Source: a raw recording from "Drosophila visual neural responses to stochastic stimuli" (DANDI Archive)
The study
The authors imaged neurons of the motion-detection circuit in the optic lobe of living fruit flies by two-photon microscopy while the flies viewed visual stimuli. They altered ion channel expression in single cell types to ask how the timing of inputs to the direction-selective T4 (light edges) and T5 (dark edges) cells bears on the speed tuning of motion detection. Mi1 is one of the excitatory inputs to T4.

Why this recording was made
It is one of many in the collection, here from a female fly overexpressing the potassium channel slowpoke in Mi1; other recordings cover control flies and flies with dominant-negative eag in Mi1. Nobody chose this clip for its content, so it may be uneventful. One panel shows GCaMP6f fluorescence in Mi1 neurons (brighter when calcium rises; 930 nm excitation). Which stimulus was shown, and when, is not stored. Stripes or uniform background flicker are probably stray stimulus light. The clip runs 0 to 59.69 s: 195 frames, each averaging 4 raw frames (about 0.31 s), assuming 13 Hz; the series header says 3 Hz, taken to be an error. Frames appear already motion-corrected, which can leave black margins and jumps; 1 px smoothing, fixed contrast, no bleaching correction. Scale and orientation are not recorded.

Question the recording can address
Does fluorescence in these Mi1 neurons change over the minute, and if so where, when and how synchronously?

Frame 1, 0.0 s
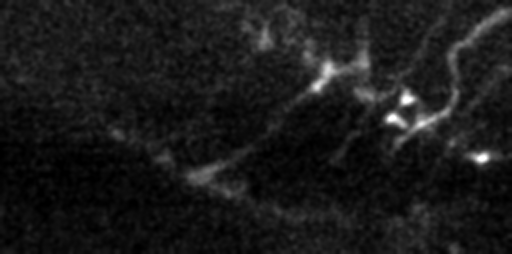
Mi1 neurons are columnar cells of the fly's medulla, roughly one for each point in visual space. Other work shows that light makes the lamina neuron L1 release less glutamate, a transmitter that inhibits Mi1. Losing that inhibition, together with GABA-dependent circuits, lets Mi1 depolarize and gain calcium (PMC6845231). Its terminals in M9/10 then release acetylcholine onto T4 dendrites in layer M10. T4 compares such inputs across neighbouring columns, so the timing of Mi1's response matters for speed tuning. This fly overexpresses slowpoke, a BK-type potassium channel opened by calcium and depolarization. Extra channels would probably hasten repolarization and shorten Mi1's responses, though one recording without a stimulus record or control cannot test that.

At the start, GCaMP6f reveals thin, branching neurites linking thicker varicosities, with a few compact swellings much brighter than the rest and a long, winding process rising from beside them. The regular, repeated columns typical of Mi1 arbors are not evident, so the plane probably cuts obliquely through a few processes, and I cannot assign layers or separate cells. Bright swellings may hold more calcium, but they may also simply contain more indicator or lie better in focus. One frame gives only a baseline; activity must show as change from here.

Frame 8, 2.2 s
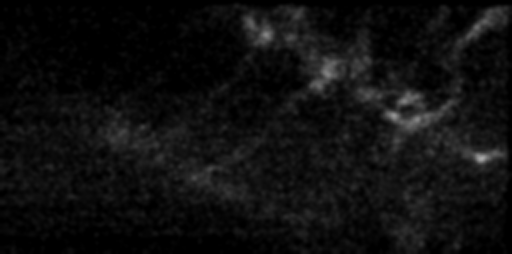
The Mi1 neurites show no calcium event I can separate from movement of the living brain. Up to 1.8 s the varicosities flicker from frame to frame; the upper compact swelling loses about half its brightness by 0.6 s and regains most of it by 1.2 s. The central varicosities begin a slower decline after 0.9 s. At 2.2 s the compact swellings and connecting neurites dim and blur within a single frame, and the shafts look about a third wider than before. The winding process loses its middle stretch while its ends remain, and the upper varicosity cluster, farthest from the bright swellings, stays almost as bright as before.

A synchronous calcium fall could dim GCaMP6f this fast, but it would not widen the arbor's outline or erase one segment of a continuous process. More probably the tissue moved while the frame was being collected, carrying some neurites out of the focal plane and smearing others; dark margins appearing at the same time also point to displacement. Muscle contractions in the fly often move the brain this way, though the cause is not visible here. Whether Mi1's calcium changed too cannot be judged until the same structures return to focus.

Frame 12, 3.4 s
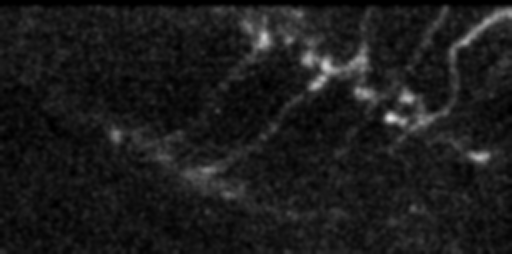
The Mi1 arbor returns to the focal plane in steps, which supports the earlier reading of tissue movement rather than a calcium fall. By 2.5 s the winding process has regained its middle stretch and the brightest swelling is compact again. Fine branches then vary from frame to frame until 3.4 s, when varicosities, thin neurites and the distant, fainter band sharpen together. A calcium rise could brighten them together but would not restore their outlines, so refocusing probably explains most of the gain; a smaller calcium change could be hidden within it.

The clearer view softens my first note on missing columns: thin neurites descend roughly in parallel from separate varicosity clusters, one of them reaching the fainter band. Known Mi1 cells carry arbors in several medulla layers along one axon, so these may be neighbouring columns cut obliquely between two layers, though I cannot say which layers.

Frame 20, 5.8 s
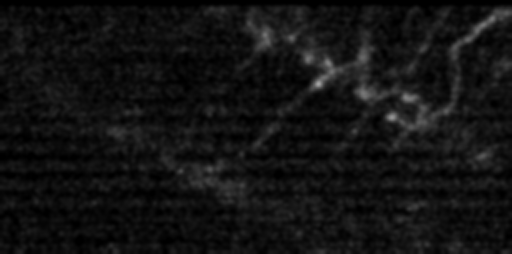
Parts of the Mi1 arbor now change in different directions. The isolated swelling beyond the winding process stays bright to 4.6 s, then loses about half its brightness by 5.5 s. Over the same second the central varicosities hold steady and the upper shaft of the winding process gains about half. Only at 5.8 s do nearly all of them dim together in one frame, although the winding process stays traceable and a bridge between two varicosity clusters remains distinct.

The swelling's fall begins in the frame after regular stripes appear at 4.6 s. The stripes are probably stray stimulus light, so they hint that the display had just changed. Mi1 cells in different columns view different points, so a change of stimulus could lower calcium in one while raising it in another. Neurites drifting in depth could also trade brightness in this way, and the shared dimming at 5.8 s looks more like movement than signalling. One coincidence cannot tell these apart.

Between 3.7 and 4.9 s the neurite from the central cluster runs unbroken into the band, supporting an axon linking two arbor levels.

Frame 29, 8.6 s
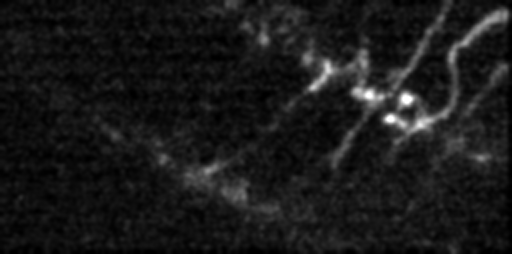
One set of Mi1 neurites brightens as a unit: the straight neurite, the bridge and the neurite continuing below it. From 6.2 to 8.6 s the bridge nearly doubles in brightness and the other two gain by half or more, while the central varicosities fluctuate without a steady climb and the farthest cluster loses about a third. Calcium rising slowly in one cell would link its parts like this. These neurites also become easier to trace, so tissue returning to their depth remains possible. The striped background persists throughout, so the climb happens within one display state.

Between 8.0 and 8.6 s the compact swellings add an abrupt gain of about 60%. The nearby winding shaft gains about half, so the rise is not confined to the swellings. Meanwhile the axon from the central cluster to the band has lost its middle again, and another process appears beyond the winding one, which suggests that some of the gain comes from focus. A decay with outlines unchanged would favour calcium.

The straight neurite now passes the varicosities and continues parallel to the central axon, strengthening the reading of neighbouring columns.

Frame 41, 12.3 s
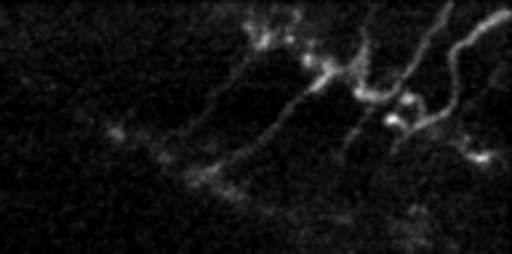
The Mi1 swellings lose their sudden brightness by 9.2 s, then nearly the whole arbor brightens together. The upper swelling falls by about 40% and the lower by a third between 8.6 and 9.2 s, while the winding process dims less. That speed suits calcium clearance reported by GCaMP6f, but one bead also merges into a smooth bridge and the central axon regains its middle, so the outlines did not stay fixed.

From 9.5 to 10.2 s the swellings, winding shaft, central varicosities, farthest cluster and isolated swelling all gain, many by more than half, and the lower swelling regains its 8.6 s level. The stripes stop at about 9.8 s, in the middle of this rise. A change of display could depolarize several columns at once; refocusing could lift them together too. Afterwards the cells diverge: the swelling pair weakens while the farthest cluster and the isolated swelling stay brighter than they were under the stripes.

By 11.1 s a second axon runs from the farthest cluster to the band, parallel to the central one, the best evidence yet for neighbouring columns linking two arbor levels. The straight neurite now curves into the bridge, with its lower continuation leaving nearby.

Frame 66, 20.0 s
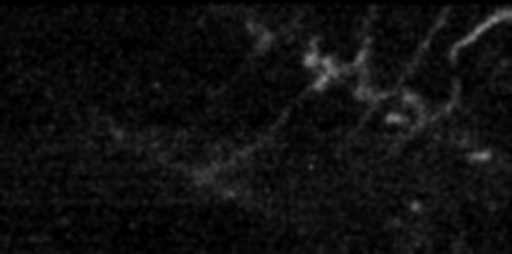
The isolated Mi1 swelling rises to a peak at 14.2 s, then loses more than half its brightness by 15.4 s and is almost gone by 16.3 s. The stripes return at about 14.8 s and last to about 19.7 s, so this repeats the fall that followed their first appearance at 4.6 s. The straight neurite brightens and fades over a similar time. The winding process does the opposite: its upper shaft more than doubles between 14.8 and 17.2 s, and its paired swellings are brightest near 18.5 s. By 20.0 s, just after the stripes stop, the pair has halved and the isolated swelling partly returns, while the winding process loses the same middle stretch as at 2.2 s.

Two repeats make chance coincidence with the display less likely. The stimulus may excite one column and quieten another, or it may provoke small brain movements that change which neurites lie in focus.

Short stalks join both swellings to the winding process, so they are probably boutons of one cell. The lower neurite now nearly lines up with the straight one, making a continuous axon with the bridge as side branch plausible.

Much of the arbor ends dimmer than at 12.3 s; defocus, bleaching or lower resting calcium could contribute.

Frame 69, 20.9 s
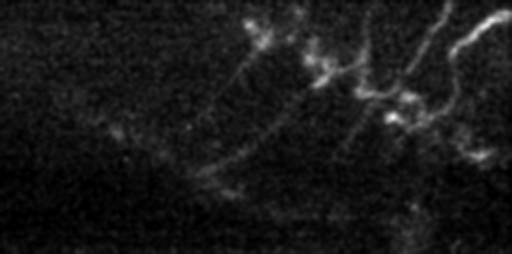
The Mi1 arbor recovers within about a second, so bleaching, which I had listed as a contributor, cannot explain the dimming at 20.0 s. The winding process regains its middle stretch faintly by 20.3 s, and its upper shaft doubles by 20.6 s, while the straight neurite first loses its lower part. By 20.9 s both are clear. The returning middle stretch points to displacement, but the isolated swelling and the farthest cluster also climb steadily from 20.0 to 20.6 s, just after the stripes stopped. The farthest cluster's axon reappears running toward the band, again parallel to the central one. A column-specific calcium rise could therefore be mixed with the refocusing.

The lower bouton of the pair offers a weak hint of calcium entry: it brightens at 20.3 s, one frame before its parent shaft, and peaks near 20.6 s. Its shape also tightens, however, and the shaft then brightens too, so focus alone could account for it. A brief diffuse background rise at 20.3 s is probably stray light.

At 20.9 s the bridge curves up toward the straight neurite, again favouring a branch there, while the lower neurite's link stays unresolved.

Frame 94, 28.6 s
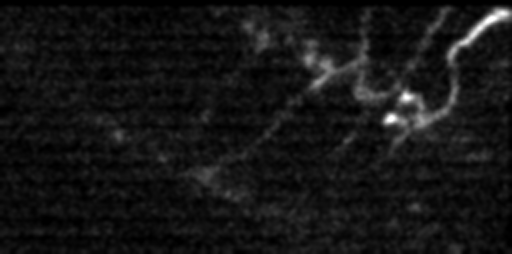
The Mi1 neurites again swap brightness when the display seems to change. Under the unstriped background the central and farthest clusters strengthen by 22.2 to 23.4 s, the central axon runs unbroken into the band, and the isolated swelling peaks at 24.6 s. Stripes return at about 24.6 s. Within two frames the isolated swelling loses over 60% of its brightness, and the farthest cluster drops to about half by 25.5 s. The winding axon rises instead: its upper shaft more than doubles by 26.5 s, and its boutons reach their brightest near 28.0 s.

This is the third such fall of the isolated swelling, each about 10 s after the last, so I now think the change is tied to the stimulus rather than to random drift. Column-specific calcium responses would explain the opposite signs. Movement of the brain evoked by the stimulus could mimic them, and a thin neurite reappears beyond the boutons as they brighten. The winding shaft was also bright at 22.2 s without stripes, so it does not follow the display strictly.

That thin neurite continues the winding process toward the band, roughly parallel to the other axons. The winding process is therefore probably another Mi1 axon, with its boutons on side stalks.

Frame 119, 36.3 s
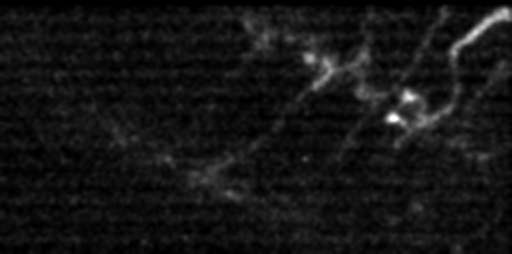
The Mi1 neurites reverse when the stripes stop at about 29.8 s and reverse again when they return at about 34.8 s. The isolated swelling brightens sharply at 30.2 s and peaks at 33.5 s, while the upper shaft of the winding axon loses more than half its brightness by 30.8 s and its boutons stay dim at 32.6 s. At 35.1 s most of the arbor brightens together, the winding shaft doubling within a frame. The isolated swelling had already begun to fade at 34.2 s; it collapses at 35.4 s and is nearly gone by 36.3 s, with the winding axon strong again, as at 28.6 s.

The repeated, opposite swings are now regular enough to suggest a response locked to the stimulus. Either two columns differ in calcium, or the two structures lie at different depths and the brain moves with each display change. The boutons regain roughly their earlier brightness, arguing against substantial bleaching there.

The boutons brighten by 33.8 s, and the shaft at their stalks gains in the same proportion; only the distant upper shaft waits until 35.1 s. This gives little support to calcium entering the boutons first.

From 33.8 s the straight neurite and the lower neurite line up past the bridge's end, strengthening the reading of one continuous axon.

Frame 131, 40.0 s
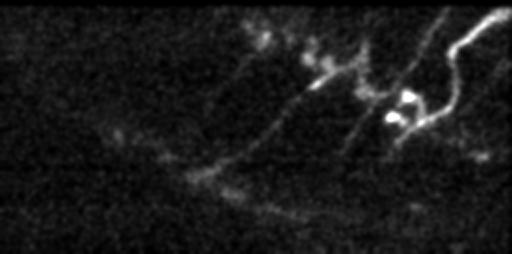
The winding Mi1 axon and its boutons give the strongest sustained rise so far, building on the gain that began when the stripes returned near 35 s. The upper shaft is already high at 36.9 s, the boutons make their main gain between 37.5 and 38.2 s, and all stay bright to 40.0 s while their outlines change little. The central cluster and its axon rise with them, but dim again by 39.4 s and only partly recover, so the lasting gain belongs mainly to this axon. Calcium entering through voltage-gated channels during the striped display could do this, and the order here gives no sign that boutons lead the shaft. The bouton stalks and lower shaft also become clearer, so better focus remains an alternative, and saturated boutons hide any peak.

The straight neurite fades at 36.9 to 37.5 s, then by 40.0 s runs past the bridge's end into the lower neurite, supporting one axon with a side branch. The isolated swelling stays dim through the striped period and reappears as the stripes end at about 40.0 s, the same relation to the display as before. Its return while the winding axon is still bright shows that the two do not switch in exact opposition.

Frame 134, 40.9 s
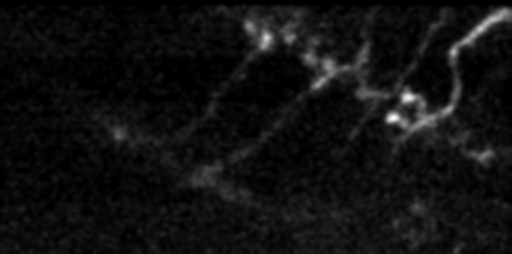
The winding Mi1 axon and its boutons lose the brightness they had held since 38.2 s, as they did when the stripes stopped at earlier changes of display. The stripes ended at about 40.0 s. The shaft at the bouton stalks and the upper bouton both dim slightly at 40.3 s, the lower bouton follows at 40.6 s, and all are down by roughly a quarter to a third by 40.9 s, although saturation may have hidden an earlier fall. Their outlines mostly persist, so calcium declining as the stimulus changed is possible.

Other Mi1 neurites gain at the same moment. The farthest cluster brightens and its axon emerges at 40.6 s, reaching toward the band by 40.9 s, and the isolated swelling recovers and gains a short arm. The central axon and the band's lower extension fade. Cells seeing different parts of the display could swap activity in this way, and a thin axon with little resting calcium could stand out simply because it became active. A stimulus-evoked shift in depth could also expose new neurites while hiding others, so the earlier rise is still not proven to be calcium.

The farthest and central axons again run side by side toward the band, supporting neighbouring columns.

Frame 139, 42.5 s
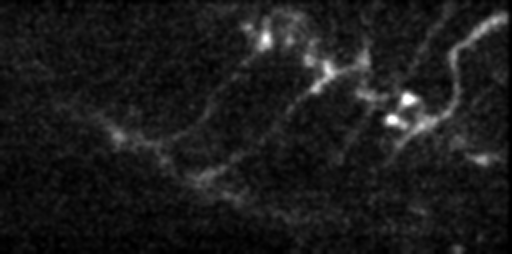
The Mi1 arbor brightens broadly in one frame after about a second of fading, much as it did at 3.4, 10.2 and 31.1 s. From 40.9 to 41.8 s the winding axon and its boutons dim and the farthest cluster weakens, while the central axon stays traceable into the band. The lower bouton recovers by about 40% at 42.2 s. At 42.5 s both boutons, the upper winding shaft and the straight neurite with its bridge gain by a third or more, the farthest cluster doubles, and the central cluster rises by about a quarter. Depolarization arriving in several columns at once, as after a common visual input, could do this through calcium channels. The upper shaft gains as much as the boutons, so the rise is not special to synaptic swellings.

Refocusing still competes strongly: the farthest axon reappears in the same frame while the middle of the central one does not gain. The background also rises, probably stray light, but too little to explain the boutons' gain. No stripes accompany it. Whether the rise decays with outlines fixed will be the test.

The farthest axon now reaches the band, which continues to the central axon's end, supporting neighbouring columns that share an arbor layer.

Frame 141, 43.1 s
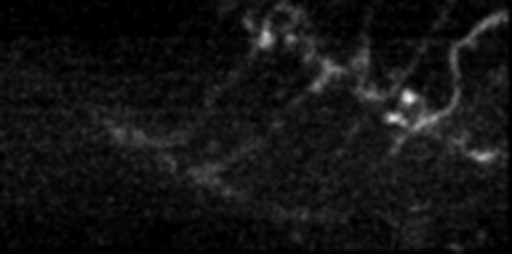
The Mi1 arbor loses the shared brightness of 42.5 s within about 0.6 s, and the loss is almost as widespread as the gain. The lower bouton falls by about a quarter at 42.8 s, while the upper one dims less, though saturation may hide part of its fall. The upper winding shaft, the farthest cluster and the far end of the band also weaken, and the central cluster is down by some 40% at 43.1 s. The straight neurite and the bridge hold for one frame, then fade. Only the isolated swelling keeps its brightness. Calcium clearance reported by GCaMP6f could be this fast, and a broad rise and fall suits a brief input common to several columns.

The outlines do not stay fixed, however: the central axon breaks up and the lower neurite almost disappears by 43.1 s. A quick excursion of the tissue through the focal plane would also lift and drop most neurites together, so the shared event remains unproven as calcium. The background darkens in bands that move between frames, probably stray light.

The straight neurite again curves into the bridge. At 42.8 s the lower neurite reaches the same junction, supporting one axon with a side branch there.

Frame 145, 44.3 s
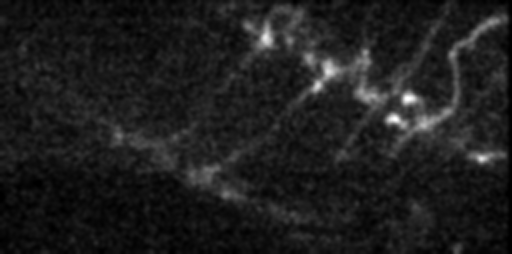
The Mi1 arbor recovers in sequence over about a second, which suits tissue sliding back through the focal plane better than one synchronous calcium entry. The central cluster brightens first, at 43.4 s, as its axon becomes unbroken into the band and the farthest axon reappears; meanwhile the boutons of the winding axon dim and the straight neurite fades. The boutons and the isolated swelling strengthen only by 44.0 s, along with the lower neurite.

The central varicosities give a weak calcium hint: they stay bright at 44.3 s while the axon leaving them thins and weakens. Calcium lingering at synaptic swellings could do this, but the farthest axon fades too, so drift probably contributes.

At 44.3 s the straight neurite runs past the bridge's end into the lower neurite, nearly parallel to the central axon. This is among the clearest support so far for one Mi1 axon with the bridge as side branch, though overlap in projection is still possible.

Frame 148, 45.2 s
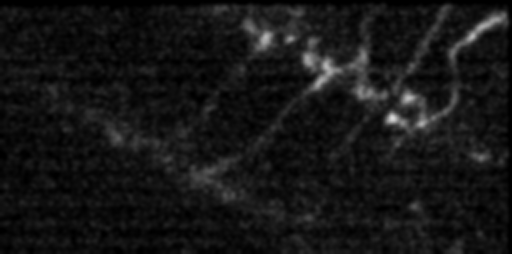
The isolated Mi1 swelling nearly halves within one frame at 44.9 s, right after the stripes return at about 44.6 s, repeating its response to earlier display changes. The winding axon moves the other way: its upper shaft gains by half at 44.6 s. Its boutons do not follow as one. The upper bouton dims slightly at 44.6 s and clearly by 44.9 s, just as its curved stalk becomes clearer, while the lower bouton first brightens at 44.6 s and weakens over the next two frames. No single calcium change spans the cell. Calcium clearing from the boutons could occur as the shaft gains, but a bouton and its stalk can also lie at different depths, so movement evoked by the display could contribute.

The central axon regains brightness by 44.6 s beside its still-bright varicosities, which weakens the lingering-calcium hint I gave at 44.3 s. Both the farthest and central axons then reach the band, before the farthest one breaks up by 45.2 s. The straight neurite strengthens to 44.9 s; at 44.6 s it curves smoothly into the bridge, with the lower neurite leaving close by, again consistent with a branch point.

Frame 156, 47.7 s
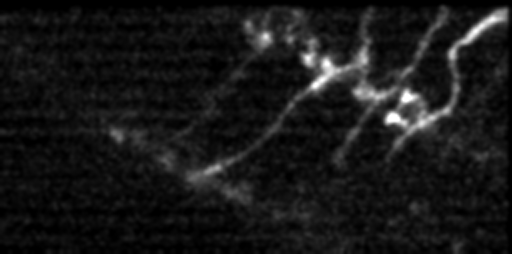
The winding Mi1 axon brightens during the striped display, as in earlier cycles, and its shaft and boutons rise together. The lower bouton and the upper shaft both gain about a third at 45.5 s, the middle of the shaft follows by 45.8 s, and the upper bouton climbs from 45.5 to 46.5 s. This gives no support for calcium entering the boutons before the shaft. The central varicosities join only at 47.4 s, so the two columns rise at different times.

The isolated swelling sinks to very low brightness, the opposite change again. Depolarization of one Mi1 cell during this phase of the stimulus could raise calcium along its whole length, while a neighbouring point in visual space is quiet. Thin axons also sharpen, so refocusing linked to the same display change could add to the gain. Both boutons stay bright to 47.7 s, but saturation could hide a decay.

The central axon now runs unbroken into the band. The straight neurite curves into the bridge and the lower neurite leaves it slightly farther along, so one Mi1 axon may kink there, with the rest of the bridge as its side branch.

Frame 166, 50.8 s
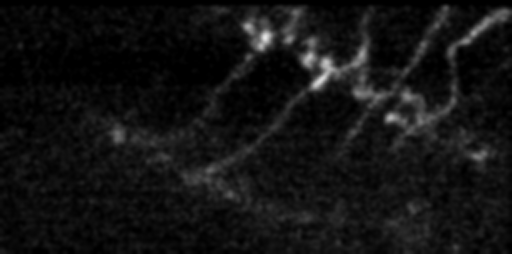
The winding Mi1 axon and its boutons hold high brightness for the rest of the striped display, then lose most of it soon after the stripes stop at about 49.8 s. Before that, the axon and the central cluster trade brightness: at 48.6 s the central varicosities peak while the boutons and middle shaft are weaker, and by 49.2 s this reverses. Neighbouring columns view different points in space, so their calcium could peak at different times.

Both boutons are bright from 49.2 to 50.2 s, then lose about half their brightness by 50.8 s and are no longer saturated. Their stalks remain traceable, and calcium clearance could be this fast. The upper bouton loses its compact core, however, so movement may contribute. The farthest cluster rises as the stripes end, its axon follows, and the isolated swelling doubles at 50.2 s, the same exchange as in earlier cycles. These repeats make a stimulus-locked cause likely: calcium that differs between columns, or brain movement timed to the display.

The isolated swelling reappears beside boutons that are still bright and outlasts them, so the two do not switch in exact opposition. Shifting dark background bands are probably stray light and too faint to explain the bouton loss.

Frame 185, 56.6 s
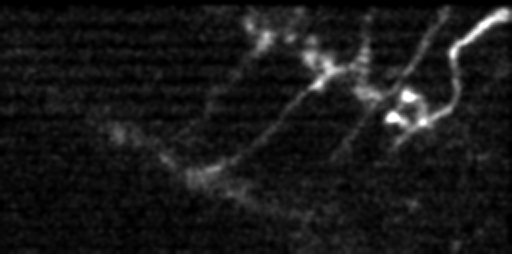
The winding Mi1 axon and its boutons surge together within two seconds of the stripes' return at about 54.8 s. From 50.8 to 55.7 s the boutons only waver and end dim. By 56.6 s the upper shaft, the bouton-stalk junction and both boutons have brightened strongly, although the shaft was already continuous along the same path. Depolarization spreading through one Mi1 cell could open calcium channels throughout it; the straight neurite gains less, and the central cluster ends little changed.

The isolated swelling, bright from 51.1 s and peaking at 53.5 s, is still clear at 54.8 s and fades from 55.1 s until it is almost gone. The farthest cluster peaks at 54.8 s and dims too, its axon becoming faint. This is the sixth fall of the isolated swelling around a return of the stripes, at intervals near 10 s.

My earlier search for an arbor-wide response was too strict, because Mi1 cells view different points and a stimulus can raise one while lowering another. The timing now makes a link to the display more than a guess. What remains open is whether each display change acts through Mi1's inputs or through a small movement of the brain.

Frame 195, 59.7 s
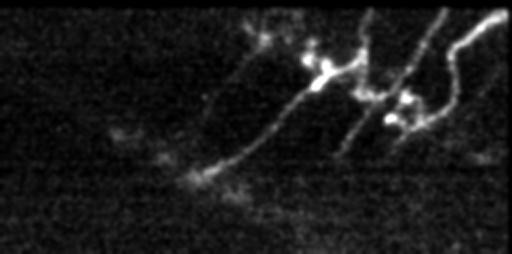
The winding Mi1 axon's surge fades unevenly: its stalk junction and upper bouton dim by 57.2 s, but its upper shaft and lower bouton first brighten further, then follow. Calcium clearance could be this fast, yet a neurite above the bridge, smeared at 56.6 s, sharpens at the same time, so focus changes too. Both boutons recover by 59.1 s, so brightness stays raised through most of the striped display.

The central Mi1 varicosities climb by about a third at 57.2 s and stay high to 59.7 s with stable outlines, the most sustained rise there. A lasting calcium rise is possible, though their axon and the straight neurite also end crisp, and saturation hides their peak.

The sharpened neurite meets both the central cluster's arm and the bridge. The bridge has brightened and dimmed mainly with the straight and lower neurites, so I still favour it as a branch of that axon that meets or overlaps the central arm.

Over the minute, these neurites follow a cycle of about 10 s: the winding axon tends to be bright and the isolated swelling dim under stripes, with the reverse between them. That fits stimulus-locked activity differing between columns. Brain movement locked to the stimulus could also produce it, and no effect of slowpoke can be established.

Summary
Mi1 neurons carry light-increment signals through the medulla: less glutamate from L1 and GABA-dependent circuits let them depolarize, calcium enters, and they release acetylcholine onto T4. Extra slowpoke channels would probably shorten that response. Here several roughly parallel neurites, probably Mi1 axons of neighbouring columns, carry varicosities, and two reach a fainter band. Neurites leave the main varicosities on both sides, so these are probably not the deepest Mi1 terminals in M9/10.

The background alternates between regular stripes and shifting flicker, about 5 s each, six times in the minute. This is probably the stimulus leaking into the recording. Mi1 fluorescence follows it. Late in each striped period the winding axon's upper shaft was 1.3 to 2.4 times as bright as late in the preceding interval and its lower bouton 1.1 to 1.8 times, while the isolated swelling was 0.35 to 0.55 times and the farthest cluster dimmer every time. Superimposed on this are brief changes shared by most neurites, at least one of which, the blur at 2.2 s, was movement. Boutons still bright at the end argue against severe bleaching there.

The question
Yes, fluorescence changes, and partly in step with the display. The average 10 s cycle explains about two thirds of the isolated swelling's variation and nearly half of that of the upper winding shaft and the farthest cluster, more than expected by chance. On average the isolated swelling halves within about 0.6 s of stripe onset; the winding shaft peaks about 2.5 s after it. The changes are largely synchronous within a neurite but opposite between some neurites. The central cluster and straight neurite show no reliable locking; both brighten late. Whether the locked signal is calcium is not settled. Shaft width was similar in bright and dim frames, and sideways image shifts do not explain the locking, which weakly favours calcium. Thin neurites also appeared and vanished, and movement in depth timed to the stimulus was not measured. The stimulus itself is unidentified, and a slowpoke effect cannot be judged from one fly.

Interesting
First, neighbouring Mi1 neurites follow the same display with opposite signs. Receptive fields at different positions, inhibitory surrounds or brain movement could explain this. Confidence in the locking is high, in calcium moderate. Background alternation with a similar 10 s period, and regions locked to that period with either sign, also occur in a control fly and in another slowpoke fly, so neither is special to this one. A calcium-insensitive red marker, volumetric imaging and the stimulus log would test it.

Second, the central varicosities and axon brightened from about 48 s, dimmed near 53 s, and were brightest from 57.2 s to the end, unlike in earlier striped periods. This could be column-specific calcium added to the cycle, or slow drift. Confidence is low. A longer recording with the same marker would help.

Third, the bridge touches both the central arm and the straight neurite, yet its brightness follows the lower neurite (correlation 0.92) and the straight neurite (0.86) more than the central arm (0.64). It is therefore more probably a branch of the straight axon. Confidence is moderate. Multicolour sparse labelling or a high-resolution z-stack would resolve it; any contact would need electron microscopy to show synapses.

